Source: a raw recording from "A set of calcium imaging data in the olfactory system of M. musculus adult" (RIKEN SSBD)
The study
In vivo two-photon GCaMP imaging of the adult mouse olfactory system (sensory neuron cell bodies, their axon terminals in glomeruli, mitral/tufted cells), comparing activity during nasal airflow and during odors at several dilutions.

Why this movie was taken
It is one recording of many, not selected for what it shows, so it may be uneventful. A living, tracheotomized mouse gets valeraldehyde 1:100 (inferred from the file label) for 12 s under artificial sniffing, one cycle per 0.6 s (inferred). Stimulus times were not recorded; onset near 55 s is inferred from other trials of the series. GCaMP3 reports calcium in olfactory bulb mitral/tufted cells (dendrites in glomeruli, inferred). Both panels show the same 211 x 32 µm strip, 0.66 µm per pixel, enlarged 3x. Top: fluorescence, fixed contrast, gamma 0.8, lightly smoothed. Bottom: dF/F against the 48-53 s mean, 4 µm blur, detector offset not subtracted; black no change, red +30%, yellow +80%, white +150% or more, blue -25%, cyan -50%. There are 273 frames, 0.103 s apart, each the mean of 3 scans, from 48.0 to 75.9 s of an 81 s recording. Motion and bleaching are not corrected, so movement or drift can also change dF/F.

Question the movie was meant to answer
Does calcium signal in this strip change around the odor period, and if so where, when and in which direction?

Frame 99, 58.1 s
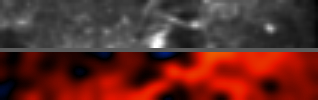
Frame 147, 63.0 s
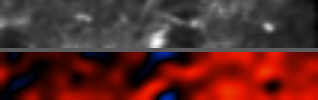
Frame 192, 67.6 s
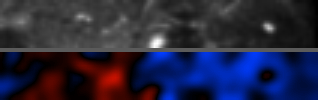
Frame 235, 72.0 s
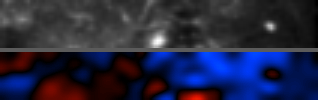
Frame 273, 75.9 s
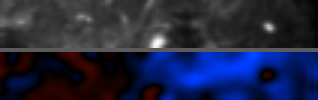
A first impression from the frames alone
The most odor-driven territory loses both resting signal and airflow pulse after odor. Shown: the territory falls from about +7% at 67.0 s to about -16% by 67.6 s, misses the wave due after 67.1 s, stays near -16 to -20% on average, and varies by only about 5 points around 72 s, against 10-15 before odor. Its pulse is back to about half size by 75.9 s. Meanwhile the neuropil above the brightest profile still swings by about 15 points, so sniffing continues. According to the notes, three other trials of the same odor repeat the decrease. Inference: adapted receptor axons could stop supplying both tonic and airflow-driven glutamate to the glomerulus they had just driven hardest. Lasting inhibition of axon terminals or of the dendrites is the main rival. Either way, the olfactory bulb would carry a glomerulus-specific trace of the last odor into airflow sensing. A slow change in focus could contribute.

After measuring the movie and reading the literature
Odor-driven patch briefly stops responding to airflow afterward
In four of four trials, when a 12-second odor ended, the strongly driven patch of one mouse olfactory bulb field dropped below its earlier level and almost stopped pulsing with each artificial sniff for about three seconds, while a neighboring strip kept most of its pulse.

What cannot be tested here: there is no odor-free trial, second odor, second dilution, flow record or presynaptic signal. Cause and odor specificity are open. What follows concerns one field, presumably one animal, in four trials.

Before odor, the right-hand territory of mitral/tufted dendrites pulses with every artificial sniff. Valeraldehyde roughly doubles its early fluorescence and enlarges the pulse more than threefold. When odor ends, near 67 s, it falls within about a second to 26-27% below its pre-odor mean in 4 of 4 trials, and its pulse drops to 6-13% of the pre-odor size for about three seconds. In the main movie this is well under the pre-odor troughs of -12%. The first reader was right and understated the loss.

It is not movement. In the other three trials the bright profile returns close to its pre-odor position and the territory is still dark. The main movie drifts, but its first second has the later displacement and a texture closer to the later one, and there the territory is at +0.7% rather than -29%. Averaging three scans, blurring and 8-bit contrast cannot make a one-sided loss that is present in the unaligned gray panel; a single plane cannot fully exclude one-sided axial change. Airflow does not stop: the middle strip keeps 67-85% of its pulse in the same window.

Several results limit the claim. The middle strip also weakens later (0.53-0.85), and the weakly driven left tissue loses over half its very small pulse in three of four trials. Across tiles, stronger odor drive goes with greater loss (-0.55 to -0.70), but mainly as a left-right contrast; within the right side the trend is weak in three trials and absent in the fourth. Halves with similar odor responses recover differently. In the right territory as a whole the pulse returns to 40-56% while the mean moves only 0-4 points, yet where the pulse recovers most the mean rises too (all). Indicator nonlinearity may deepen the apparent loss.

The simplest account, inferred at about 55%, is reduced input from adapted receptor neurons: prolonged odor weakens glomerular responses peripherally, and suppressed mitral/tufted calcium usually accompanies reduced glutamate. Inhibition of dendrites or terminals, or dendritic after-hyperpolarization, is a serious rival at about 35%.

After-odor suppression of odor-excited glomeruli is already described in awake mice. What remains new is the near-loss and partial return of the airflow pulse. The probable source paper could not be read and may show it.

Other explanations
1. Lasting inhibition or intrinsic after-hyperpolarization of the dendrites, or presynaptic GABA inhibition of terminals (about 35% as main cause). FOR: mean below the pre-odor troughs; proposed for after-odor suppression in a check. AGAINST: nothing here separates it. Not excluded.
2. Focus or lateral shift (under 5% as main cause). FOR: the main movie shifts by 2-3 px; post-odor texture differs from pre-odor, most in the right territory. AGAINST: the first second of the main movie is displaced as after odor and its texture matches post-odor better (left 0.73 vs 0.46), yet the territory is +0.7% then and -29% later. In the other three trials the profile returns to within about 0.5 px vertically and 1.5 px laterally and the fall is the same. The profile moves only about 0.15-0.2 px per sniff before odor. Out-of-plane change restricted to one side cannot be measured in one plane.
3. Weaker sniff pump at odor offset (about 5% as sole cause). AGAINST: middle strip keeps 67-85% in p1. FOR a contribution: the middle strip drops to 0.53-0.85 in p2 and the left tissue loses over half in three of four trials (near floor). No flow record exists.
4. GCaMP3 nonlinearity: small pulses are under-reported at low calcium. May exaggerate depth. AGAINST as full account: the right pulse rises from 0.06-0.13 to 0.40-0.56 while the mean moves only 0-4 points.
5. Bleaching, saturation, repeated frames: no duplicates, 0.04% saturated; left tissue mean stays within 6%.

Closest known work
Nearest opened: PMC13066794 (passages). Awake Thy1-GCaMP6f mice, mitral/tufted glomerular dendrites, 5 s odors; glomeruli excited by odor are suppressed after it, giving an inverted afterimage. Same: after-odor suppression of the driven glomeruli in the same compartment. Differs: awake passive presentations; in the passages read the airflow-locked pulse is not isolated. It cites Patterson et al. 2013 for an odor afterimage; that paper was not found or read. Left as new: near-loss of the airflow-locked pulse and its partial return, in one field.
PMC4585128 (passages): 30 s odor lowers later odor responses by peripheral adaptation; tests odor pulses minutes later, not airflow seconds later.
PMC8059884 (passages): suppressive mitral/tufted calcium goes with reduced glutamate; adaptation among proposed causes; not an after-odor airflow test.
PMC3027679 (passages): airflow alone entrains some rat mitral/tufted cells; no after-odor loss in passages read.
PMC13116878 (passages): airflow-evoked receptor activity contributes to basal glomerular activity; checks 10-14 min after long odor.
PMC7378796 (passages): sniff-locking of receptor and projection neurons; no after-odor loss in passages read.
PMC4299258 (Connelly 2015): not openable.

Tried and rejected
Motion as the cause: rejected by realignment and by the displaced first second. Total airflow stop: rejected by the retained middle-strip pulse. General dimming: isolated profile minus surroundings does not fall consistently (0.277 to 0.269 in 23; up in 22 and 24; 0.301 to 0.288 in 25). Fine grading by odor drive: narrowed after the within-side test failed in trial 25. Fully separate pulse and mean recovery: narrowed, because where the pulse recovers most (lower half, far right) the mean also rises by 4-10 points. Pulse phase shift: too small and inconsistent to claim. Three last searches were refused, so the literature coverage is limited.

